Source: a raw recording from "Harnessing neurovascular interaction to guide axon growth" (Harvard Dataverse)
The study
The authors grow human brain endothelial cells (hCMEC/D3) and pericytes as microvessels in a collagen/hyaluronan gel inside a microfluidic device, for use in spinal cord repair, and test their barrier function.

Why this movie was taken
It is one of several fields of device 5, inferred to be a May 2017 pilot of the barrier assay, at about day 6 of culture. 4-kDa FITC-dextran is perfused through the gel, outside the vessels. No thrombin (used elsewhere to disrupt the barrier) is mentioned for this file; culture condition is unknown. Grey is one 488 nm channel showing both GFP pericytes (bright cells) and dextran (diffuse); endothelial cells are unlabelled, and dye-excluding cells or lumens look dark. Single confocal plane, 1.24 µm/pixel, 203 frames over 0-132.8 min with pauses; steps 30 s, then about 40 s from frame 128. Pump rate, from file names: unknown at first, 1 µL/min from frame 67 (40.2 min), 3 µL/min from frame 128 (78.8 min). Perfusion onset is unrecorded. Fixed contrast, gamma 0.7; up to 6% of the field saturates. Not registered, so drift can move cells out of plane. Abrupt view changes at frames 180, 181, 183, 184, 193 and 194, and scattered seams, are artefacts. The field need not contain a lumen.

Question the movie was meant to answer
How does dextran fluorescence change over time in the gel and within any vessel structures in this plane?

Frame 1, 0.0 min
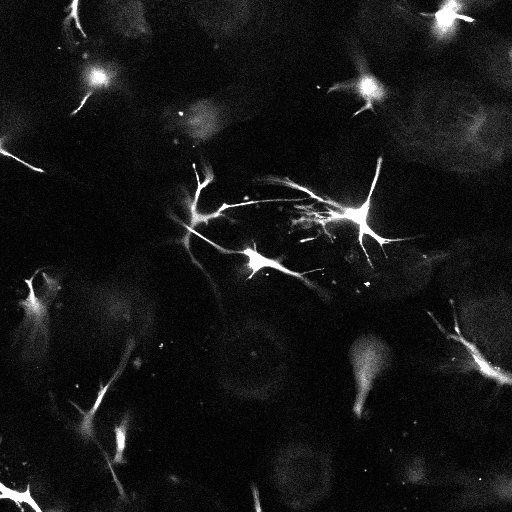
This gel is a simplified model of the brain's microvessel wall. hCMEC/D3 endothelial cells can assemble into tubes sealed by tight junctions, and pericytes normally lie along the outside of such tubes, extending processes that steady the vessel and support its barrier. The collagen/hyaluronan matrix stands in for the surrounding tissue. The assay asks where 4-kDa FITC-dextran goes: a molecule this small should move readily through the gel's pores by flow and diffusion, but intact cell membranes exclude it, and a sealed endothelium should slow its entry into a lumen.

At this moment the matrix holds little detectable dextran, since the space between cells is almost black and GFP pericytes supply nearly all the signal. Those pericytes are well spread, with branched, tapering processes gripping the matrix in three dimensions; the soft blobs and faint rings are probably cells above or below the plane. Near the centre, several pericytes reach long processes around a shared dark area, and one sends a spray of fine branches into it. They may be contacting unlabelled endothelial cells there, or simply one another and the matrix. Without dye around it, that dark area cannot be called a lumen; arriving dextran should show which regions exclude it.

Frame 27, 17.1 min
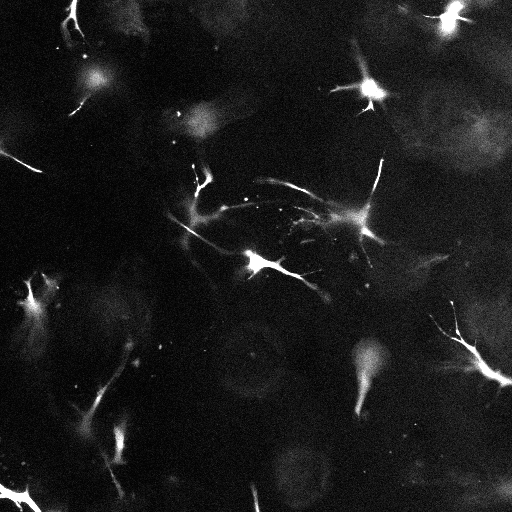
Dextran is probably beginning to reach this part of the gel. From about 11 minutes the space between cells turns faintly grey, more around the forked pericyte at the field's edge and the star-shaped pericyte than among the cells on the opposite side. That unevenness suggests tracer entering from one side, though the rise is small and the perfusion start unknown. A 4-kDa dextran diffusing through an open gel would need tens of minutes to even out over a millimetre, so a lasting gradient is plausible. No sharply bounded region yet stays dark against the dye, so neither a lumen nor barrier function can be judged.

The central many-branched pericyte blurs and dims, mostly between 6 and 11 minutes, and its bridge to a neighbour fades. This is probably focal drift rather than retraction: its outer processes keep their positions, while the star-shaped pericyte sharpens and the one below stays bright. The pericytes otherwise hold their shapes and anchorage, with no clear migration.

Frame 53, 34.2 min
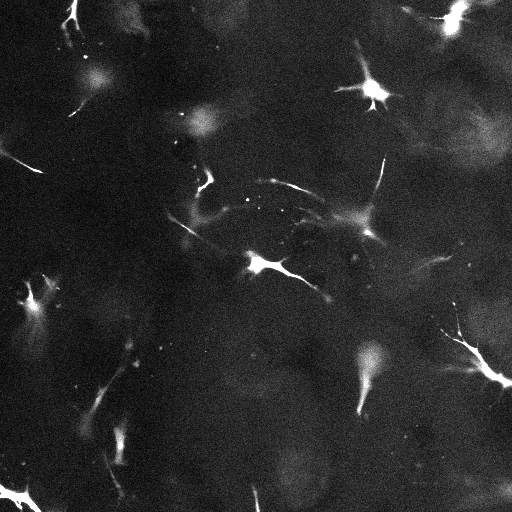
Dextran is now clearly spreading through the matrix, supporting the earlier reading that tracer comes from the side of the forked pericyte. The gel brightens gradually, and the rise has crossed the centre and, from about 22 minutes, reached the far side, which stays much darker. By the acquisition times this step covers about 13 minutes. Dextran of this size diffuses at roughly 130 µm²/s in water [PMC3821608], which would carry it about 450 µm in that time, so diffusion alone could explain this, although slow flow may help.

The dye is starting to reveal what excludes it. Small dark spots appear beside the outer tip of the bright central pericyte and near its many-branched neighbour, and a soft-edged dark patch emerges beside the club-shaped pericyte from about 21 minutes. These are probably unlabelled cells, perhaps endothelial, but none has the continuous wall of a lumen. Most of the area framed by pericyte processes brightens with the gel, making one sealed lumen there less likely.

The pericytes stay anchored; fading of some thin processes fits continued focal drift and falling contrast better than retraction.

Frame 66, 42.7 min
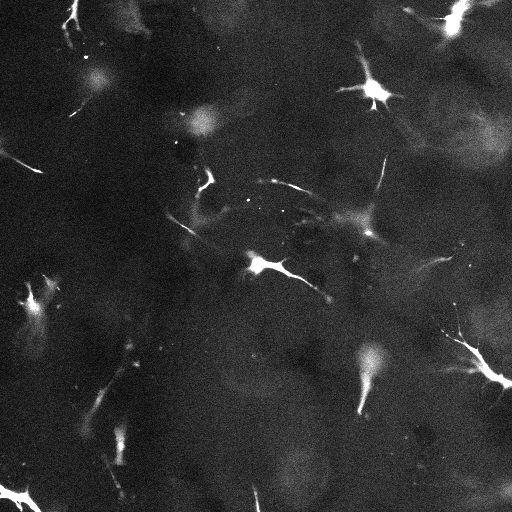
Dextran keeps seeping into the matrix, and the cells now stand out by what they keep out. The gel brightens slowly and steadily, still less on the far side. That fits a front flattening as tracer moves down its gradient, though the rather straight edge of the darker region may come from something else, such as a structure in or above the gel or an imaging seam. By the acquisition times this step ends at 34.9 min, before the 1 µL/min setting recorded from 40.2 min, so it says nothing about that flow rate; it is a baseline for it.

The dark spots beside the central pericyte's outer tip and near its many-branched neighbour gain contrast. Others are now clearer below the round, blurred pericyte and in the gel beyond the club-shaped one. They stay dark while their surroundings brighten, as intact membranes would cause. Their small, rounded outlines suggest unlabelled cell bodies, but one plane cannot exclude narrow tubes cut across.

The pericytes stay put; only fine branches of the many-branched cell fade further, probably from focal drift and lost contrast.

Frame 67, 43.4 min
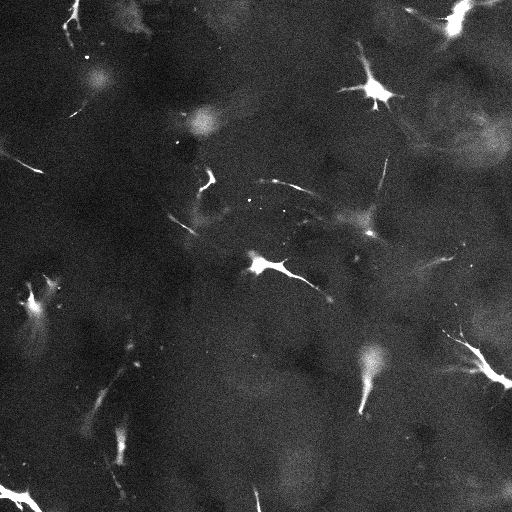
Dextran has kept loading the matrix across a pause in recording. The acquisition times put 5.3 minutes between this view, the first at the 1 µL/min setting, and the previous one. The gel is about 17% brighter, which matches the slow rates of rise before and after, so the new pump setting brings no visible jump. Every part of the field shares in the rise, and the far side remains darkest.

The cells are carried together by a small movement of the gel or stage, rather than moving themselves. The pericytes and the bright specks between them sit about 1.4 µm over in the same direction, keeping their spacing. Fine branches of the many-branched pericyte and the thin upper twig of the forked one also change brightness, which fits a slight change of focal plane better than retraction. Pressure from perfusion could have flexed the soft matrix, but ordinary drift explains it equally well.

The matrix looks more mottled, and the dark patches beside the many-branched cell and the central pericyte's outer tip stand out slightly more. Some of that comes from the extra dye around them and some probably from the changed plane; no patch has gained a continuous wall.

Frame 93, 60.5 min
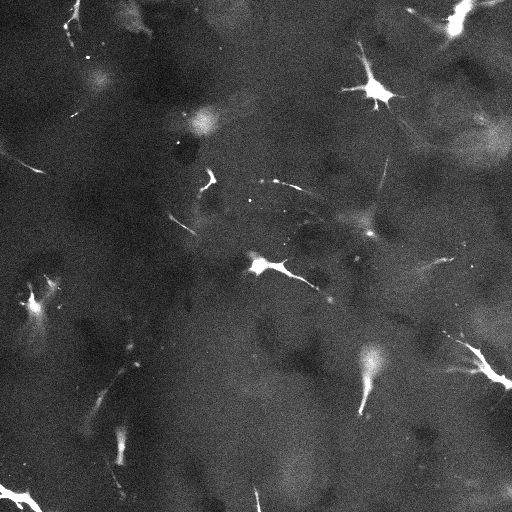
Dextran continues to fill the matrix, slowly and without a visible step. About 13 minutes into the recorded 1 µL/min setting, the gel has brightened gradually on both sides but remains darker on the far side. This fits diffusion with perhaps slow flow, rather than a sudden flow-driven front.

Exclusion is now clearer because the surrounding dye has risen. The rounded spots below the blurred pericyte, near the many-branched cell and at the central pericyte's outer tip stay dark, while similar ones emerge on the far side, including above the pericyte with the short, splayed processes. The patch beside the club-shaped pericyte now shows a dark, branching extension. This could be a spread or elongated endothelial cell, several touching cells, or a vessel cut obliquely just out of focus. Without a resolved wall enclosing an interior, its darkness does not demonstrate a barrier.

The pericytes stay anchored. The thin arched process looks fainter and more beaded, probably through slight defocus and lost contrast, though local thinning is possible.

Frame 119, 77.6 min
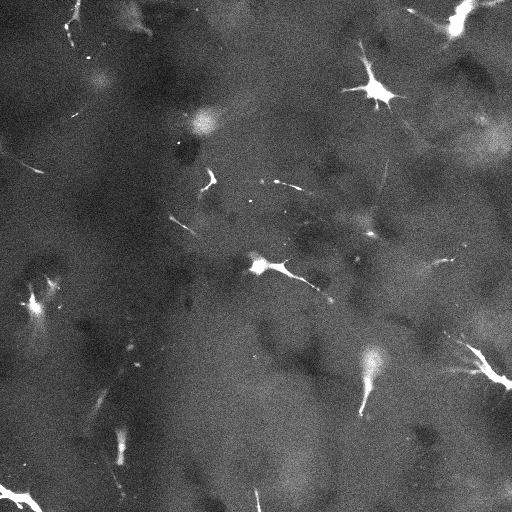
Dextran keeps accumulating in the matrix through the 1 µL/min period, as a slow rise with no sudden front. The far side brightens too but still lags, so the tracer has not evened out. Diffusion with modest flow remains sufficient to explain this.

What excludes the dye keeps excluding it. Over these 13 minutes the gel gains about a third in signal. The branching patch beside the club-shaped pericyte and the spot below the blurred pericyte both keep their outlines and stay at a little under half the brightness of the gel around them. An elongated dark region between the forked and star-shaped pericytes is now clearer as well. An unchanging ratio fits intact cells, probably unlabelled endothelial cells, some spread or joined, with light from dye above and below leaking into the plane. A slowly filling lumen should have drawn closer to the gel, though with no resolved wall a permeability cannot be assigned.

The pericytes neither migrate nor visibly reshape. Fine processes fade further, including the slender one above the rod-like pericyte, while cell bodies stay in place. Focal drift, bleaching or lost contrast is likelier than coordinated retraction.

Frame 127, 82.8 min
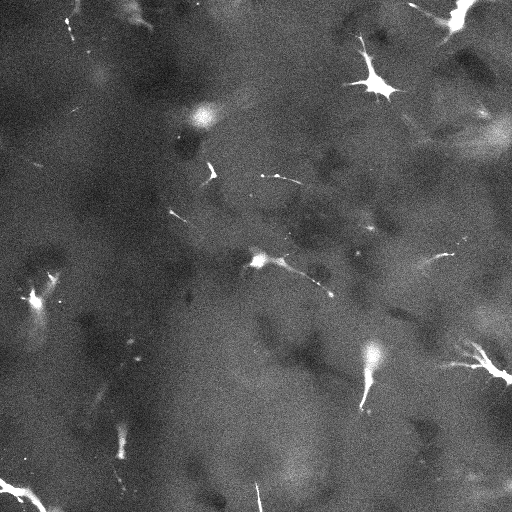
The whole gel shifts as a unit, carrying a slightly different slice of the cells into the focal plane. In a single 30-second step at about 69.5 min by the acquisition times, all the pericytes move the same way by about 7 µm. At the same step, the central pericyte's body dims while its outer tip brightens, the slender process above the many-branched cell disappears, and the edge pericyte near the club-shaped cell shows more of its fan of branches. Gains and losses this abrupt are unlikely to be growth or retraction. The arched process regains focus at its beaded end, which favours defocus over local thinning. Three neighbouring fields of the same device shift by 6-7 µm in the same direction at the same moment, so the device or stage moved rather than this patch of matrix flexing. The 3 µL/min setting cannot be the cause, since it is recorded only from 78.8 min, after this view.

Dextran shows no clear step in the gel, only its slow rise. The branching dark patch persists across the shift, and its thin extension toward the club-shaped pericyte is sharper, so this excluding structure has some depth. It still shows no wall enclosing a lumen.

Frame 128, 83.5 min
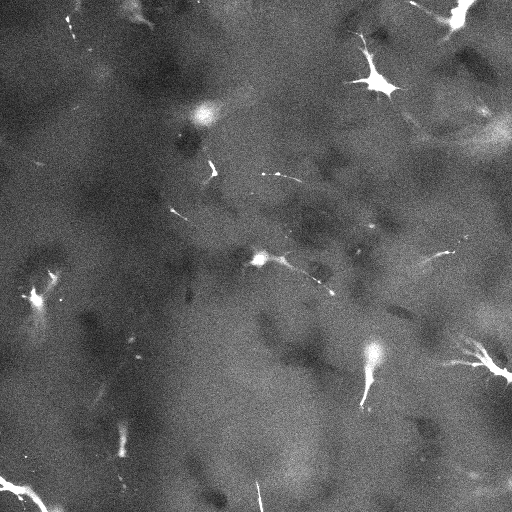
Dextran has gone on loading the matrix at its earlier pace through a second pause in recording. By the acquisition times, 8.7 minutes separate this view, the first at the 3 µL/min setting, from the previous one. The gel is about 16% brighter throughout the field, including the far side. That is the rise expected from the rate before the pause, so it is neither a sudden jump nor a response to faster flow. The pericytes do not brighten with it, and the arched process and the central pericyte's outer process look a little fainter, which argues against stronger illumination and fits slight refocusing.

The excluding regions keep pace in proportion. The spot below the blurred pericyte and the branching patch stay at a little under half the brightness of the gel around them, as intact cells seen through some out-of-focus dye would, and the elongated region near the forked pericyte also stays dark. None shows a lumen wall, so this is not a barrier measurement.

The pericytes shift together by about 2.5 µm, keeping their shapes and spacing. Neighbouring fields shift by the same amount, so this is stage or device drift, not migration.

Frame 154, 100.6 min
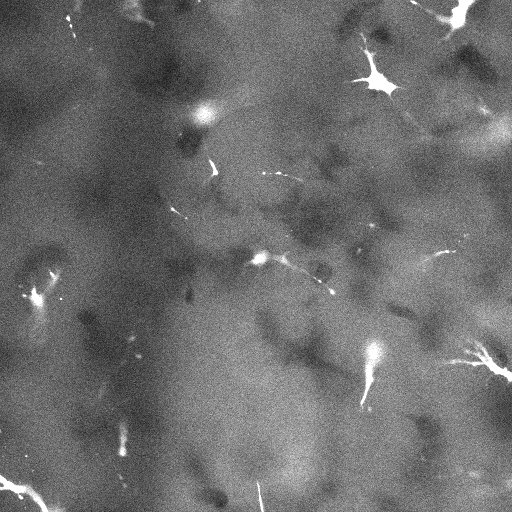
Dextran keeps loading the matrix under the 3 µL/min setting at practically the same steady rate as under 1 µL/min, with no step and no travelling front. A threefold faster pump therefore makes no visible difference to loading here so far, so supply through this gel is probably limited by diffusion or by flow that bypasses it. The far side brightens as well but still lags.

The excluding structures hold their outlines. The one beside the star-shaped pericyte's upper process grows darker relative to the gel, probably as it comes into focus, while the spot below the blurred pericyte and the branching patch keep the same fraction of the gel's brightness, which fits intact cells. The round body beside the central pericyte's outer tip now shows a dark rim around a greyer interior. That could be a rounded cell blurred by out-of-focus dye, or a small tube cut across; its interior cannot be followed well enough to measure leakage.

Most pericytes stay anchored. The star-shaped cell's lateral process looks slightly shorter and its upper process shifts while neighbours stay still, so slight local remodelling is possible, though a tilt in focus could mimic it.

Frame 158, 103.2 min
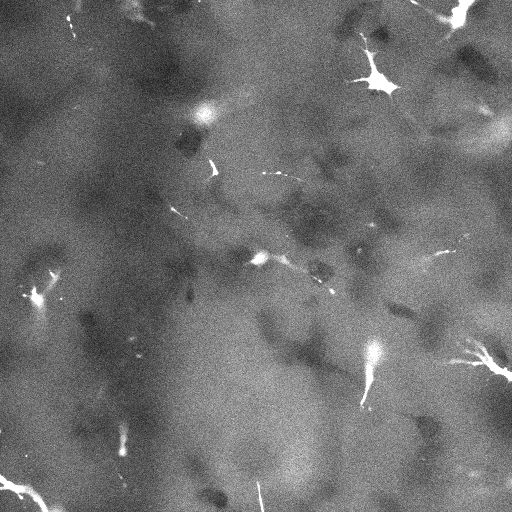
The matrix and its cells are close to steady over these 2.6 minutes. Dextran shows no clear further rise at 3 µL/min, and the far side still lags, as expected for slow loading over so short a time.

A slightly different slice of the cells is probably in focus. The excluding bodies below the blurred pericyte and beside the central pericyte's outer tip gain sharper edges, while the star-shaped pericyte's faint trailing process fades, although the cells barely move sideways. The body at the outer tip now looks mottled and mostly dark rather than like a clean ring around a grey core. This makes a rounded cell, with some out-of-focus dye, likelier than the small tube considered earlier. The excluding structure below the club-shaped pericyte resolves into rounded lobes, perhaps adjoining unlabelled cells, still without a lumen wall.

The star-shaped pericyte's lateral process no longer looks shortened, which weakens the suggestion of local remodelling and favours focus. The other pericytes stay anchored.

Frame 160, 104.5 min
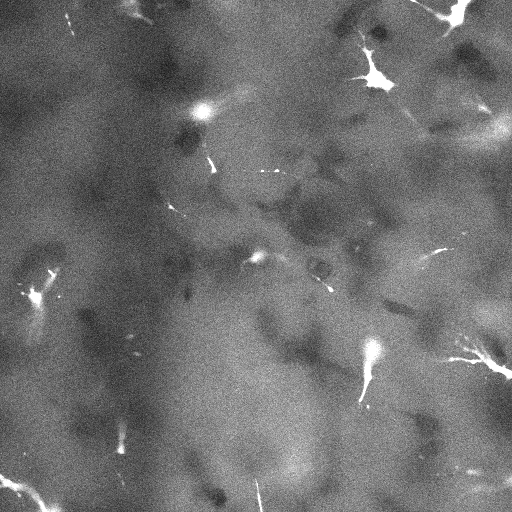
The cells stay in place while a slightly different slice of them comes into focus; the view briefly jumps to other cells in the lower two thirds of the field at 103.9 min and does not return to exactly the same depth. All the pericytes sit a few micrometres over in the same direction, so this is not migration. The central pericyte's body and the process leading to its outer tip dim, the arched process loses its far end, and the star-shaped pericyte's trailing process reappears. Gains and losses together within 80 seconds support the focus explanation over retraction or growth.

The new slice sharpens several excluders: the round one beside the star-shaped pericyte's upper process, the rod-like one above the club-shaped pericyte, and the lobes below it. These look like separate cell bodies. The body at the central pericyte's outer tip again has a faint dark outline, with an off-centre dark patch, so a small tube cut across remains possible, though a rounded cell is still likelier.

Dextran in the gel shows no clear change, and the far side still lags.

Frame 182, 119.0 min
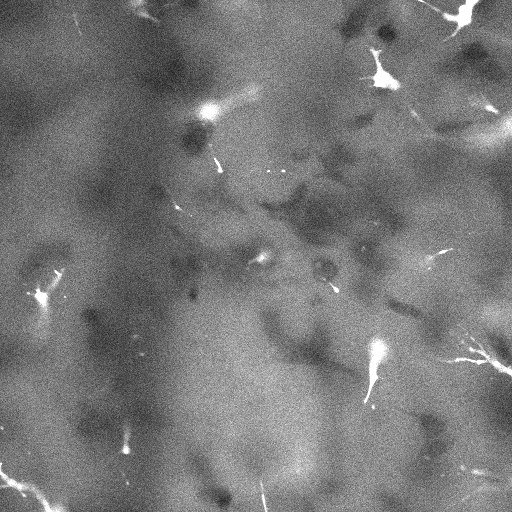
Dextran is evening out across the field. Over about 17 minutes of the 3 µL/min period the gel gains only about 12% overall, most of it before 112 min by the acquisition times, and then holds nearly level. The gain is uneven: the far edge brightens by about a quarter while gel near the club-shaped and edge pericytes barely changes, so the outermost far-side gel now matches the near side. The darkest gel forms a band between the centre and the far-side pericytes, with lighter gel beyond, so shadowing or a local structure may contribute as well as a gradient.

The dark bodies and the branching patch persist at the same fraction of the gel's brightness, without filling, as intact cells would. The body at the central pericyte's outer tip keeps a dark rim around a mottled, greyer interior, so a cell or a small tube remains possible.

The pericytes drift together by about 6 µm late in the interval, mostly across a pause and a brief jump of the upper field to other cells. Over the last two views the star-shaped cell loses its fine upper tip and the arched process its links between beads, while the blurred pericyte's process brightens. That favours drift and refocusing over migration or retraction.

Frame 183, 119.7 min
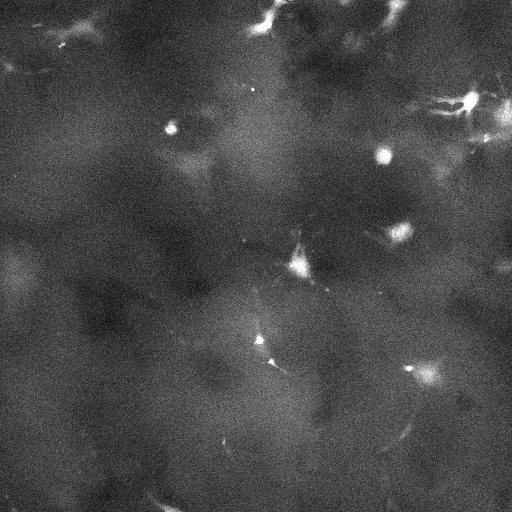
The system itself probably did not change in these 40 seconds. The microscope is showing a different part of the gel, one of the abrupt view changes in this recording. None of the followed pericytes can be matched here: the star-shaped, forked and club-shaped cells are all absent, and others appear fully formed, which no migration or retraction could achieve so fast. The broad light and dark pattern of the gel, including the lighter central strip and its darker flanks, partly resembles that of the usual view, so this is probably another depth at much the same place. The gel's lower signal therefore cannot be read as dextran washing out. That depth may hold less tracer, or return less light.

The new pericytes do add something about the culture. One sends out two nearly parallel processes around a narrow dark gap, and another has a triangular body with fine extensions, so these cells also spread into the matrix. Others look rounded, either because they are poorly spread or because they are cut through the body or out of focus. The dark areas here are broad and soft-edged, with no lumen wall, so barrier function cannot be judged.

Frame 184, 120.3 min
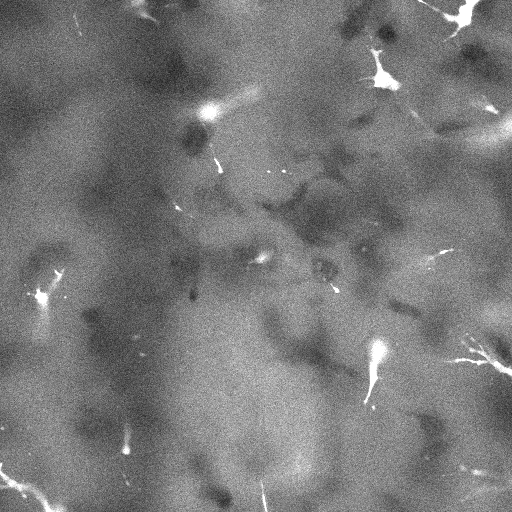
The original cells and gel are back in view, still intact, so the previous frame was a brief look elsewhere and not an event in the culture. The blurred pericyte, the star-shaped cell, the club-shaped cell and the edge pericyte with its fan of branches reappear in their familiar arrangement, with no sign of retraction or migration. The gel here is again well filled with dextran, which confirms that the low signal at 119.7 min was not washout. Real clearance and refilling by diffusion could not happen in 40 seconds.

The excluders also persist. The round body below the blurred pericyte and the branching patch beside the club-shaped cell remain dark, as intact cells would. The body at the central pericyte's outer tip still has a dark rim and a speckled, greyer interior, so a rounded cell or a small tube both remain possible. The darker band of gel on the far side, with lighter gel beyond it, is still there, so it is a stable feature of this view, though its cause is unresolved.

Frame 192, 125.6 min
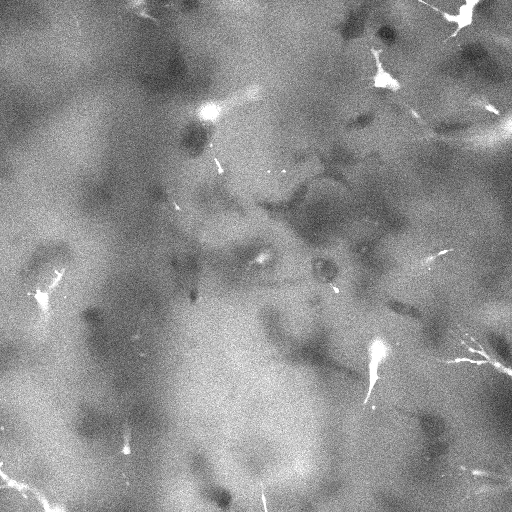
Dextran is now entering from the opposite side. Over about six minutes at the 3 µL/min setting the gel at the far edge brightens by roughly half, the centre by about a quarter, and the gel around the edge pericyte hardly at all. The gradient that had pointed away from the forked pericyte's side since loading began has reversed: the far side is now the brighter one. Two neighbouring fields of the same device surge a few minutes earlier, so a change in dye supply reaching the device's gel in turn is likelier than stronger illumination or a change in depth here. No new pump rate is recorded, so its cause is unknown. The dark band gains by the same proportion as its surroundings and keeps its place among the cells, so it is not itself a dye front.

The excluders keep the same fraction of the gel's brightness even as dye around them climbs, as intact cells would. The body at the central pericyte's outer tip shows a clearer dark rim around a greyer interior, though a rounded cell or small tube still cannot be separated, nor leakage measured.

The pericytes keep their positions; fading fine tips, including the star-shaped cell's lateral twigs, fit slight refocusing and reduced contrast better than retraction.

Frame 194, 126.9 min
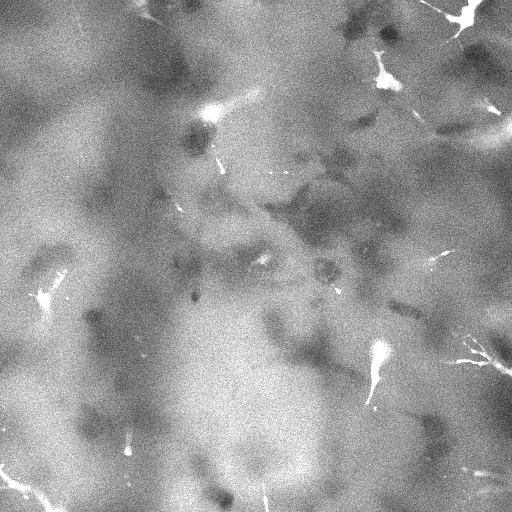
Dextran keeps flooding in from the far side. In only 80 seconds the gel gains about 9% overall, most at the far edge and least around the edge pericyte, one of the fastest rises yet, so the reversed gradient steepens. The brief view of other pericytes in darker gel at 126.2 min is another jump in imaging position. It affects only the upper part of the field, while the dextran-filled gel and cells below stay as they were, so nothing washed out or moved that fast.

The pericytes return about 2.5 µm over in the same direction with their spacing kept, probably in a slightly different slice. The arched process regains a faint link between its beads, supporting a continuous process that had gone out of focus rather than one that broke up.

The excluders remain dark, and a faint rounded one emerges within the dark band, probably another unlabelled cell. The body at the central pericyte's outer tip looks mottled again with a less distinct rim, so its ring-like look depends on focus, which favours a rounded cell over a tube.

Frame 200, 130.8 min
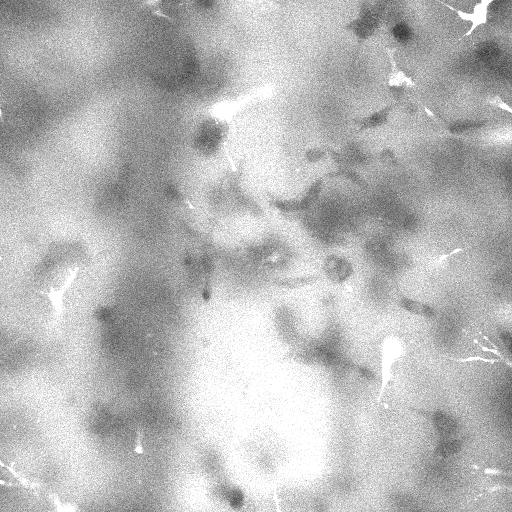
A dye front sweeps across the matrix from the far side toward the forked and edge pericytes. Far-side gel makes most of its gain first and flattens by about 129 min, just as the near side begins to rise; near-side gel gains most after 128 min, and the field as a whole brightens faster than at any earlier point. Since this surge began, its half-way point has crossed about 550 µm in some five minutes. Diffusion at about 130 µm²/s [PMC3821608] would cover about half that distance, so flow through the gel probably carries much of this dextran. The gel and cells also slide together by roughly 14 µm, but two neighbouring fields slide equally without brightening much, so the slide does not explain the rise. The pale area beside the club-shaped pericyte is now saturated and cannot report further loading.

The excluders keep their outlines and their share of the gel's brightness. The one below the star-shaped pericyte shows tapered ends, suggesting a spread unlabelled cell. The body at the central pericyte's outer tip regains a clearer rim around a lumpy interior, still without a resolved lumen.

The pericytes keep their spacing. The fading beads of the arched process and the dimmer fan of the edge cell suggest refocusing and lost contrast rather than retraction.

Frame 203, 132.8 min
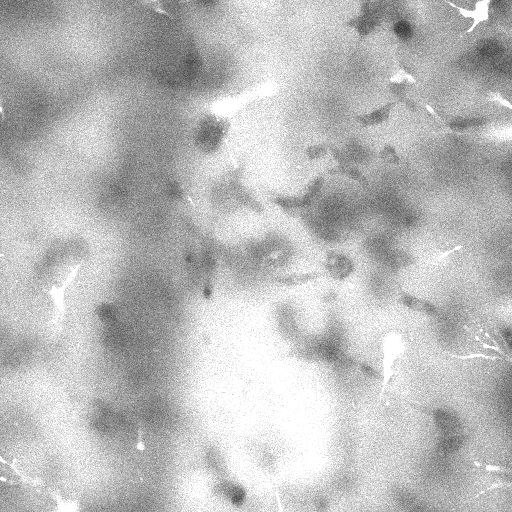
Dextran loading levels off, first on the far side: over these two minutes the far-side gel no longer brightens, while gel around the edge pericyte still gains about a tenth as the tail of the front arrives. The far side remains the brighter one, so the gradient is still reversed. The pale area beside the club-shaped pericyte remains saturated and could hide further loading.

The pericytes move together by a few micrometres. In the last 40 seconds the star-shaped cell loses its thin upper process while the edge cell's fan regains fine twigs, which fits refocusing better than retraction and growth.

The excluders, including the tapered one below the star-shaped pericyte and the branching patch, stay darker than the gel in the same proportion as before, as intact cells would. The body at the central pericyte's outer tip now has dark material inside its rim, more like a rounded cell than an open tube, though not conclusively. Overall, the recording shows dextran loading slowly from one side, then rapidly from the other, around persistent, probably cellular excluders; without a resolved lumen, it does not measure endothelial permeability.

